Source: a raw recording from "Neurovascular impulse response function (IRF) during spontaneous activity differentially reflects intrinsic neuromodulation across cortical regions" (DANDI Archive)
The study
The authors image the dorsal cortex of awake, head-fixed mice through cranial windows during spontaneous activity, and ask whether the coupling between neuronal activity and blood changes depends on neuromodulators.

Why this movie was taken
It is one of many resting-state recordings, made without a stimulus; this excerpt was not chosen for what it shows. The mouse is a female Thy1-jRGECO1a (Thy1_302) with an implanted cannula and a window over one hemisphere, anterior up. Left: population neuronal calcium (jRGECO1a). Middle: norepinephrine (GRAB-NE). Right: total haemoglobin, i.e. blood volume; dilating vessels brighten. All show the same field as change from each pixel's clip median: brighter is more, darker is less; black is outside the exposed cortex. Single cells are not resolved. 181 frames, 0.3 s apart, cover 0 to 54 s; middle and right panels have every other frame interpolated. Fluorescence was corrected for haemoglobin absorption, but vessel artefacts can remain; motion and bleaching were not corrected. Scale not recorded. Pupil, whisking and movement were also recorded: pupil is widest about 8-12 s and 24-28 s, smallest after 40 s; movement peaks about 24-26 s.

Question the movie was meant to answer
How do calcium, norepinephrine and blood volume vary over the cortex and time at rest, and how do they relate to each other and to arousal?

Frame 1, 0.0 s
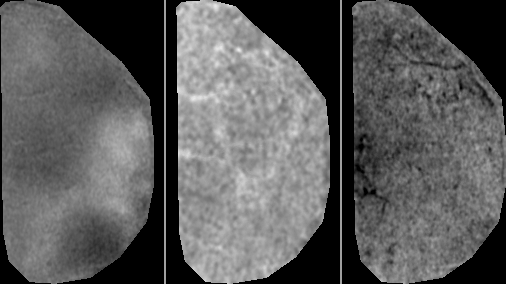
The dorsal cortex of this awake mouse combines three coupled systems. Excitatory neurons, carrying Thy1-driven jRGECO1a, raise their calcium when they fire, so each pixel sums activity from many cells and neuropil. Locus coeruleus axons spread through the whole cortex and release norepinephrine, reported by GRAB-NE, as arousal rises. Surface arteries feed penetrating arterioles whose smooth muscle sets blood volume. In other work, local activity dilates these vessels within about a second or two, while norepinephrine tends to constrict them, so blood volume may reflect both. With no stimulus, this recording tests how the three vary together.

At the start, the population activity is regional: calcium is above its median in a lateral band, probably somatosensory cortex, and low in a posterolateral patch, probably visual cortex. Norepinephrine is modestly raised and nearly even across the hemisphere, as expected of diffuse release; its bright threads probably follow vessels and may be residual haemoglobin artefact. Blood volume is slightly low medially and anteriorly, and branching vessels anterolaterally and near the presumed midline edge are darkest, suggesting that they are narrower than their clip median. No calcium-like pattern appears in the blood, but one frame cannot reveal a delayed response.

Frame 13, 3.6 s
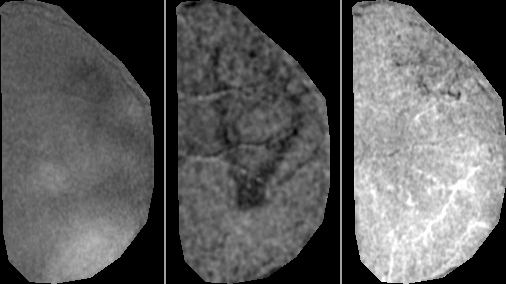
Blood volume rises across most of the hemisphere as GRAB-NE falls, as expected if vessels are released from noradrenergic constriction, though the sensor signal cannot settle the cause. GRAB-NE peaks at 0.6 s, when blood volume is lowest, passes its median near 2.4 s and is well below it by 3.6 s, when a posterolateral branching vessel, probably an artery, brightens as if dilating. Blood volume begins to recover, dips again at 2.4 s, then rises; a few anterolateral vessels stay low.

Neurons activate in short-lived patches while anterior and lateral cortex falls strongly quiet at 1.5 and 2.4 s: a posterolateral focus from 1.2 to 2.4 s, a medial patch at 2.4 s, then visual cortex by 3.6 s. The focus precedes dilation by a plausible coupling delay, but dilation spreads well beyond it, so local firing alone is a poor explanation.

A fixed band and central patch in GRAB-NE are brightest when blood is lowest and darkest when it is highest, as residual haemoglobin absorption would be. In other work, widefield GRAB-NE signals resembled those of inert GFP [PMC12119086], so part of the opposition may be optical. Paired bright and dark vessel edges suggest brain motion, weakening my earlier reading of midline vessels as narrowed.

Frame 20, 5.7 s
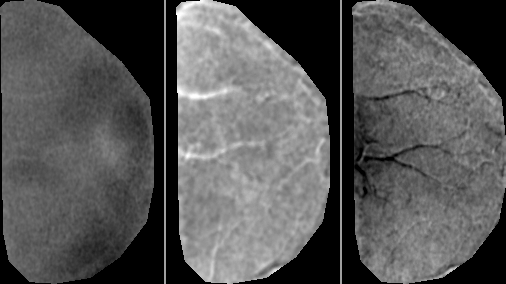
The neurons activate across the hemisphere at 4.2 to 4.5 s, about 3% above their median, and norepinephrine rises with them, as a brief arousal event would produce. GRAB-NE climbs from its low at 3.6 s to above its median by 4.8 s and is raised again at 5.7 s, probably reflecting locus coeruleus firing. Blood volume falls overall but not as a mirror image: it drops at 4.2 s, recovers at 4.8 s while GRAB-NE is still rising, then declines to end lowest near the midline as the posterolateral artery's dilation fades.

Visual cortex is active until 3.9 s, then activity spreads, with sharp lateral and anterolateral foci, probably in somatosensory cortex. By 5.1 s most regions are quieter, though small foci recur. Anterolateral blood volume, well below its median at 4.2 s, is above it from 4.8 to 5.4 s, about a second after those foci. This fits neurovascular coupling overlying a broader fall, although the filling is not confined to the foci.

Medial branching vessels darken at 4.2 s, nearly vanish at 5.4 s and darken again at 5.7 s, an interpolated frame. Such rapid reversals suggest motion mixed with volume change. Their bright GRAB-NE counterparts are probably haemoglobin artefact; the diffuse rise is better evidence for norepinephrine.

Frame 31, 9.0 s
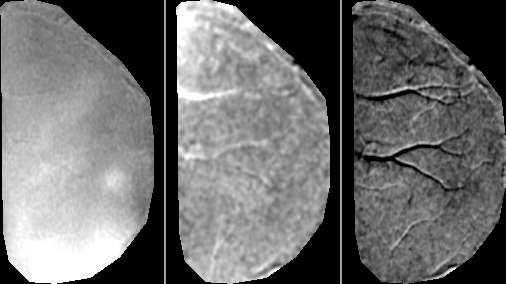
The cortex is in a sustained aroused state in which neuronal calcium and norepinephrine are raised together while the pupil widens. Calcium is about 1 to 3% above its median through most of the period, with peaks at 6.9 and 8.1 s, and GRAB-NE peaks near 6.6 s and is still high at 7.8 s. Blood volume is lowest at 6.0 to 6.6 s, especially medially, as noradrenergic constriction would predict, but it has recovered by 7.8 s, before GRAB-NE falls at 8.4 s. Relaxing constriction therefore cannot have started that recovery; the preceding neuronal activity is likelier.

The GRAB-NE band and central patch brighten while blood is low, repeating their dependence on blood volume, so they are better read as residual haemoglobin absorption than as places of greater norepinephrine release.

Posterior cortex, probably visual, falls quiet at 8.7 s, then surges within 0.3 s to about 8% above its median at 9.0 s, with most of the hemisphere following more weakly and a discrete lateral focus. GRAB-NE rises again, mostly anteromedially, while blood volume dips; no dilation yet accompanies the surge. Strong paired bright and dark vessel edges at 9.0 s indicate brain motion, so vessel outlines and the anteromedial GRAB-NE rise are uncertain.

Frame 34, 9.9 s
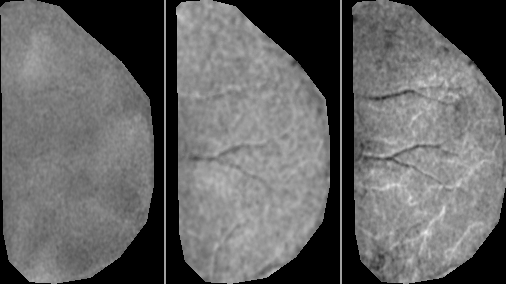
The cortex-wide neuronal surge subsides over about half a second, and arteries then fill, as neurovascular coupling predicts. Calcium peaks at 9.3 s, when it has spread into central and lateral cortex, and by 9.6 s is concentrated in lateral, probably somatosensory, and posterolateral foci. At 9.9 s it has dropped from about 5% to under 2% above its median, so the cortex remains mildly active rather than silent, with a patch in anteromedial, probably motor, cortex.

Blood volume starts rising anterolaterally by 9.6 s; thin branching vessels, probably arteries, then brighten across lateral and posterior cortex. The last frame is interpolated, so their onset is known only to lie between 9.6 and 10.2 s. The dilation does not copy the calcium map: the posteromedial corner, among the most active areas, is still low. Anteromedial cortex, least active in the surge, also stays low.

GRAB-NE eases only slightly from 9.0 s and is still clearly above its median, so relief from noradrenergic constriction is an unlikely cause of the filling. The anteromedial GRAB-NE excess at 9.0 s vanished in 0.6 s alongside the paired vessel edges, so I suspect that part of it was motion.

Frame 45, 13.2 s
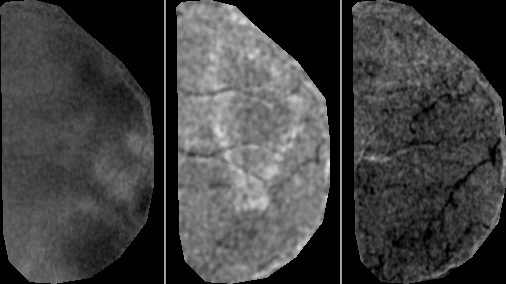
The arteries first reach their fullest and then lose volume strongly, while norepinephrine also declines. The posterolateral and lateral vessels stand out brightest near 10.2 to 10.8 s, fade by 11.4 s and are the darkest lines at 13.2 s. Such a wide swing supports calling them arteries.

GRAB-NE drifts down from about 0.6% above its median at 10.2 s to below it at 12.6 s and is only slightly above it at 13.2 s, when blood volume is near its minimum. The emptying therefore runs opposite to what rising norepinephrine would do; it looks more like the end of the activity-driven dilation, with an undershoot. The bright GRAB-NE band and central patch at 12.0 and 13.2 s appear as blood falls and are probably haemoglobin artefact rather than norepinephrine. The medial vessel's rapid reversal suggests motion.

Neurons leave the aroused state: calcium falls widely, leaving short-lived lateral foci, probably somatosensory. Posterior cortex falls first, from 10.8 to 11.4 s, about 4% below its median, within a sharply bounded area matching the one that surged. Neither GRAB-NE nor blood volume dims there at the same moment, so a quiet period in visual cortex is likelier than a shadow. Posterior blood volume peaks as calcium drops, about two seconds after the surge.

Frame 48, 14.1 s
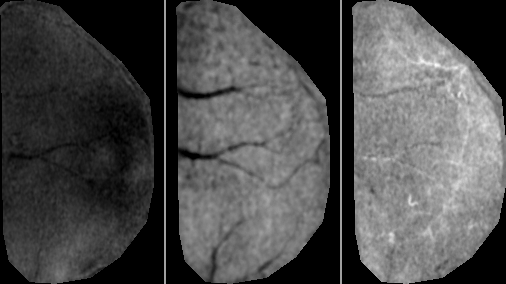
The arteries reverse from constriction to filling in about a second, and blood volume rises across the hemisphere, most strongly laterally. The dark lateral artery loses its contrast by 13.8 s, an anterolateral branch brightens, and the rise continues at 14.1 s (interpolated). GRAB-NE stays close to its median throughout, so no fall in norepinephrine explains the start of filling. The lateral foci, probably somatosensory, are active through 13.5 s, making delayed neurovascular coupling a plausible contributor; this revises my earlier view of them as lacking a vascular response. The filling extends well beyond them and is nearly uniform, so conducted dilation or a systemic pressure or vasomotor swing may dominate.

Neuronal calcium then drops: the foci fade by 13.8 s, posteromedial cortex is briefly more active, and by 14.1 s the hemisphere is about 2% below its median, the lateral cortex most.

The bright GRAB-NE band fades as blood returns, as haemoglobin artefact should. The medial vessels darken strongly in GRAB-NE and faintly in calcium, without matching blood filling, so motion or residual haemoglobin absorption is likelier than norepinephrine loss.

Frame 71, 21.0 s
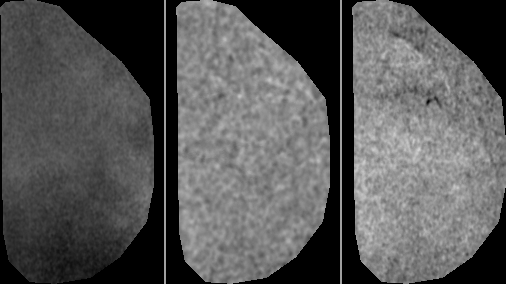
The arteries complete a hemisphere-wide filling while norepinephrine stays near its median, so blood volume is not simply mirroring it. Blood volume is highest at 14.4 s and still high at 15.3 s, when the posterolateral artery, dark at 13.2 s, stands out brightly. A posterolateral calcium focus beside it is seen only from 15.0 s, once the vessel is full, so it cannot have started the filling. By 16.5 s blood volume has dropped below its median as GRAB-NE also falls, the opposite of noradrenergic constriction.

Neurons activate anterolaterally at 15.6 s and centrally and posterolaterally at 16.2 s, then again anterolaterally at 16.8 and 17.4 s. Anterolateral branches, probably arterial, fill from 17.4 to 18.0 s, a plausible delayed response to that nearby activity. At 18.3 s a strong lateral focus, probably somatosensory, fires while central and posterior cortex is deeply quiet; by 19.8 s most cortex is quiet except a far lateral area, while posterior blood volume rises.

GRAB-NE is low from 16.5 to 19.8 s, fitting the lull between pupil peaks, then rises evenly to slightly above its median by 21.0 s as calcium recovers. Posterior blood volume remains high, so any constriction is delayed or weak.

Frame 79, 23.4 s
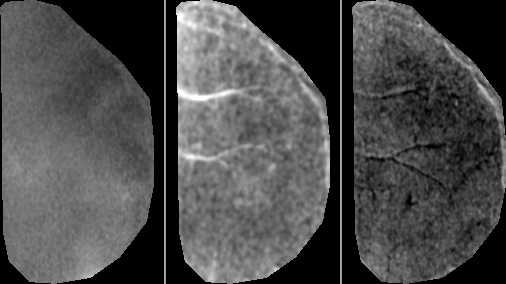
The arteries fill briefly, then blood volume collapses across the hemisphere as movement approaches, without a matching rise in norepinephrine. GRAB-NE slips just below its median by 21.6 s and stays near there, so the rise at 21.0 s was short-lived. The dark band reappears while blood is high, as haemoglobin artefact should. Meanwhile anterolateral branches, probably arterial, brighten, most at 22.2 s. A calcium focus lies near them at 21.3 s and most of the hemisphere is active at 21.9 s, but filling may already have begun, so firing is only a possible trigger.

Between 22.8 and 23.4 s blood volume drops steeply everywhere. GRAB-NE is raised only anteromedially and along medial vessels, while lateral and central cortex stays near or below its median. A diffuse release of norepinephrine is therefore not shown, and noradrenergic constriction is a poor explanation for the drop. Its speed, with bright edges and paired vessel outlines, suggests motion or a systemic change as well as any real constriction.

Neurons quieten by 23.1 s, especially laterally, then reactivate medially and posteriorly by 23.4 s as blood falls. Activity and blood volume move oppositely at that instant, though dilation may lag.

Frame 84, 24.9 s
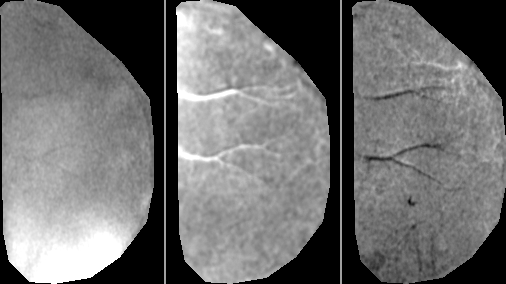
The animal enters its strongest arousal episode: neurons and norepinephrine rise together as movement nears its peak. GRAB-NE is near its median at 24.0 s, above it by 24.6 s and climbing at 24.9 s (interpolated), most strongly anteromedially. Neurons quieten broadly at 23.7 s, sparing a medial focus that fades by 24.6 s without matching local dilation. At 24.9 s most of the hemisphere is active, and posterior cortex, probably including visual areas, reaches about 8% above its median within 0.3 s. Posterior GRAB-NE and blood volume show no such step, and the area matches the one that surged at 9.0 s and whose vessels filled afterwards, so real firing is likelier than stray light.

The lateral arteries refill before this burst, so it cannot have caused it. Branches anterolaterally begin to brighten by 24.0 s and stand out by 24.6 s, when blood volume has recovered to near its median across most of the hemisphere. Diffuse GRAB-NE hardly changed between 23.4 and 24.0 s, so waning constriction does not explain the recovery; the medial vessels' bright-dark-bright reversal implicates motion in part of it.

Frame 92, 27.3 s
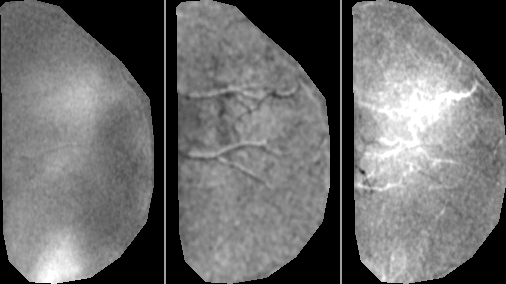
Neurons, norepinephrine and arteries all respond to the movement peak, and local neurovascular coupling is plain even while norepinephrine is high. Calcium is raised across the hemisphere at 25.2 s, then stays high to 27.0 s in a sharply bounded central to medial territory, probably sensorimotor limb cortex. GRAB-NE rises broadly to about 1.5% above its median and holds there from 25.2 to 26.4 s, the clearest diffuse release so far.

The branches within the active territory begin filling at 25.8 s; the lateral artery feeding them, where calcium is much lower, follows at 26.4 s, and a diffuse blush, probably microvascular, occupies the territory by 27.0 s. This order suggests that dilation starts near the active cells and is conducted upstream, as in pial arteries of awake mice, where it travels about 1 mm per second [PMC7481125].

Since filling begins while GRAB-NE is at its peak, relief from constriction cannot explain its onset. Anterior cortex, less active, instead loses blood until 26.4 s, as noradrenergic constriction would predict. GRAB-NE is still raised at 27.0 s but falling as anterior blood recovers; its dark central patches overlie filled vessels and are probably haemoglobin artefact.

The posterior calcium surge eases by 25.8 s, and posterior blood volume rises strongly by 26.4 s, supporting real firing there.

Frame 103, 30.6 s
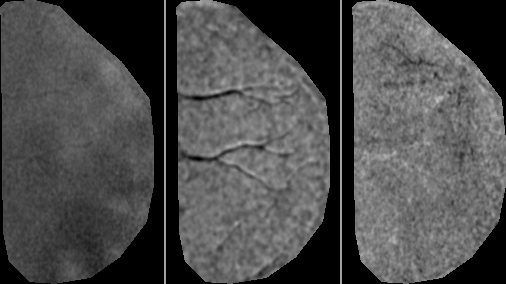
The central arteries return to baseline after their driving activity ends. The diffuse, probably microvascular, blush is already fading at 28.2 s, while GRAB-NE is just below its median, so the fading follows the loss of firing rather than a norepinephrine rise. The lateral artery stays full at 28.8 s and has mostly emptied by 30.0 s. This delay is consistent with conducted dilation outlasting its local source. By 30.6 s anterolateral branches are slightly dark, perhaps a mild undershoot.

Neurons in the central territory quieten by 28.2 s, then reactivate with posterolateral cortex at 28.8 s, but only briefly. GRAB-NE rises with that burst to about 0.7% above its median and is back near it by 30.0 s. No sustained filling follows within 1.8 s, perhaps because the burst is too short or because norepinephrine opposes dilation. The posterior calcium burst at 27.3 s is also gone by 27.9 s without later filling there.

The central dark GRAB-NE patches vanish as the vessels empty, supporting haemoglobin artefact. The paired edges at 30.0 s indicate motion, so that uniform blood drop, partly reversed by 30.6 s, is uncertain.

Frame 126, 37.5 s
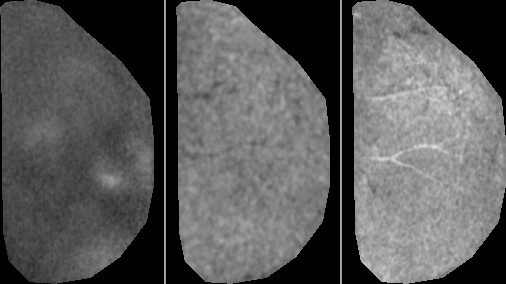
The cortex settles into regional fluctuations, interrupted by one brief hemisphere-wide event, as expected while the pupil narrows. Neurons activate medially and along the posterior margin at 31.8 s, then anterolaterally at 33.0 s. At 34.2 s a lateral band and a posterolateral focus, probably somatosensory, are active while anterolateral and posterolateral cortex are strongly quiet. Posterior cortex, probably visual, flips to active at 35.1 s and quiet at 36.3 s, perhaps synchronised low-arousal activity. At 36.6 s calcium rises across most of the hemisphere for a single frame and GRAB-NE jumps from about 0.9% below its median to 1% above it, then declines to near its median by 37.5 s. Shared activation is plausible without overt pupil widening, but the brightest vessels and medial edge suggest that motion inflates the jump. A discrete posterolateral calcium focus appears by 37.5 s.

Anterolateral arteries are dark by 36.0 s, while posterior blood rises. Each follows the local calcium change by one to two seconds, as neurovascular coupling predicts, and both precede the GRAB-NE jump. Blood dips only slightly with the jump and rises broadly by 37.5 s.

Paired vessel edges from 31.8 to 34.2 s indicate motion. By 37.5 s the medial vessels are evenly bright, so genuine filling is likelier; they may be veins.

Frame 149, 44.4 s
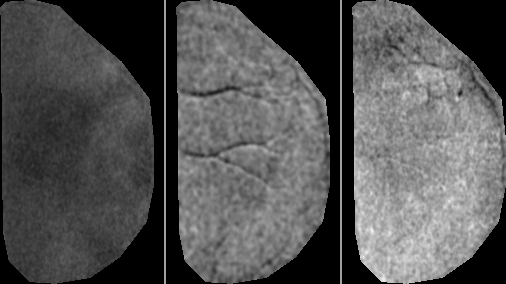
Blood volume keeps swinging although the pupil is reaching its smallest, but norepinephrine does not reliably oppose it. GRAB-NE is low from 39.0 to 41.4 s while blood volume goes from high to clearly low, with anterolateral and posterolateral vessels darkening, so constriction by norepinephrine did not start that fall. At 42.0 s GRAB-NE rises just above its median with blood still low; much of this is the band and central patch that follow blood volume. Blood then jumps to well above its median at 42.6 s, and by 43.2 s has fallen again while GRAB-NE reaches a deep minimum, against the expected opposition. Hemisphere-wide reversals within 0.6 s are also fast for arterial muscle, so motion or systemic pulsation may contribute.

Neurons brighten diffusely at 39.9 s, show a posterolateral focus at 41.1 s, quieten by 42.3 s, then fire intensely at an anterolateral focus and more broadly posterolaterally at 43.2 s. By 44.4 s this burst has ended; arterial branches just behind the focus have lost most of their dark contrast and the surrounding tissue fills, a plausible coupling delay. Filling is strongest posteriorly, including cortex that was quiet, so local firing is not the whole explanation.

The medial vessels' rapid reversals weaken my reading of genuine venous filling at 37.5 s.

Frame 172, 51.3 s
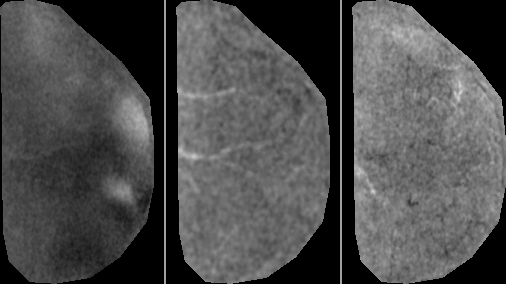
Lateral cortex now fires in repeated local bursts, probably somatosensory, while the pupil is small, and nearby arteries fill about a second later. Neurons are active anterolaterally to laterally at 45.0 to 45.6 s and farther back by 46.8 s; the anterolateral arterial branches stand out by 46.2 to 46.8 s and the posterolateral artery at 48.0 s. Paired foci at 48.9 s, followed by a weak hemisphere-wide rise at 49.2 s, precede anterolateral filling at 50.1 s (interpolated), although GRAB-NE shows no matching fall, favouring neurovascular coupling. The same pair fires strongly at 51.3 s, suggesting connected areas; no new filling is visible yet.

Norepinephrine falls deeply, to about 1.7% below its median at 47.4 s, fitting low arousal. Posteromedial blood is very low at 46.8 s while GRAB-NE is already falling, so noradrenergic constriction cannot explain that trough. Blood then rises almost everywhere by 48.0 s, as waning constriction would allow, and both signals are closer to their medians by 48.9 s. The dark GRAB-NE band at its deepest as blood peaks shows that haemoglobin artefact exaggerates part of this opposition. Medial vessels again reverse rapidly and oppositely in the two signals at 48.9 s, as artefact would.

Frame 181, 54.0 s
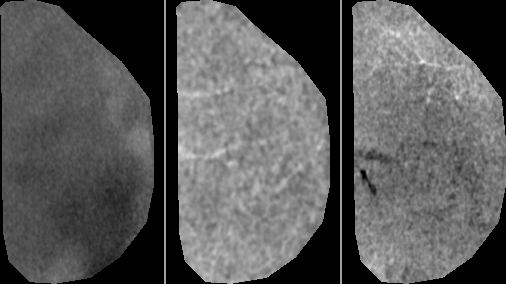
The lateral neurons' burst spreads into most of the hemisphere, and blood follows about a second later. The paired foci merge into a broad lateral to central active zone at 51.6 s; at 51.9 s nearly all of the hemisphere is active, most strongly along the posterior margin, and by 52.2 s only central and posterior patches remain. By 52.8 s activity is gone. This rapid succession suggests a propagating wave through connected areas, though a separate hemisphere-wide activation arriving after the foci would look similar. GRAB-NE rises slightly with it, from below its median at 51.6 s to just above at 52.2 s.

Blood volume is low at 51.6 and 52.2 s, then rises by 52.8 s along a lateral band and in anterolateral branches, probably arteries. The trough begins while GRAB-NE is below its median and the filling starts without a marked fall in it, favouring neurovascular coupling. Filling anterior to the burst may reflect conducted dilation.

By 54.0 s GRAB-NE rises broadly and central and posterior blood falls modestly, as noradrenergic constriction would predict, but anterolateral branches remain fairly full. A posterior-margin burst at 53.4 s has no clear local filling yet. The medial vessels remain artefact-prone.

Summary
Neurons in this awake cortex fire in shifting regional patterns, and norepinephrine rises with their hemisphere-wide level. GRAB-NE and median calcium correlated at about 0.64 with no lag. Both were high at 4–10 s, during the first pupil widening, and highest at 25–27 s, around the movement peak, when GRAB-NE reached about 1.5% above its median.

Blood volume followed neither hemisphere-wide signal closely. It swung every few seconds, and its opposition to GRAB-NE was weak overall (correlation −0.2, not distinguishable from chance shifts). The opposition is visible at 0.6–3.6 s and 6.0–6.6 s, but GRAB-NE was near its median in the deep blood troughs at 13.2 and 23.4 s.

Local firing predicted local blood better. The clearest case came at movement: central to medial cortex was active to 27.0 s, its branches filled from 25.8 s, and the lateral artery stayed full until 28.8 s. Posterior surges at 9.0 and 24.9 s were also followed by posterior filling within two seconds. Later, lateral bursts from 45.0 s preceded filling of nearby arteries, and one burst became nearly hemisphere-wide at 51.9 s.

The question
The movie answers this partly. In two-second averages, pupil size correlated with calcium (0.86) and GRAB-NE (0.76) but not with hemisphere-wide blood volume (−0.04). With the hemisphere-wide signals removed, local blood volume followed local calcium by about 1.2 s (median correlation 0.32). The same delay appeared in another recording of this mouse, and coupling persisted at 1.2–1.8 s in one recording under noradrenergic blockade, so local coupling does not need norepinephrine.

Whether norepinephrine constricts these vessels is not settled here. In one control recording from another mouse, a sensor unable to respond to norepinephrine also opposed blood volume (about −0.5 at 1.8 s), so opposition alone is not evidence of constriction. Motion, particularly at 9.0, 23.4 and 30.0 s, adds uncertainty.

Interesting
1. Arterial filling began in the active central territory at 25.8 s, reached the lateral artery by 26.4 s and outlasted the activity, despite high norepinephrine. This fits dilation conducted upstream through vessel-wall cells, which travels about 1 mm per second in awake mice [PMC7481125]. Moderate confidence, because the order spans one sampling interval. Two-photon diameter measurements along the artery, with endothelial conduction blocked, would test it.

2. Two lateral foci were active together at 48.9 s and 51.3 s; the second time they merged at 51.6 s and nearly the whole hemisphere was active at 51.9 s. They may be connected somatosensory areas seeding a travelling wave. Confident of the sequence, unsure of the areas and wave. Sensory mapping, faster imaging and silencing one focus would test it.

3. A fixed band and central patch in GRAB-NE looked like structured release but followed blood volume inversely (correlation −0.83). Fixed blood-dependent patterns also occurred with the non-responding sensor, so uneven haemoglobin correction is likely. High confidence that it tracks blood, moderate about why. Imaging an inert fluorophore in the same mouse would test it.

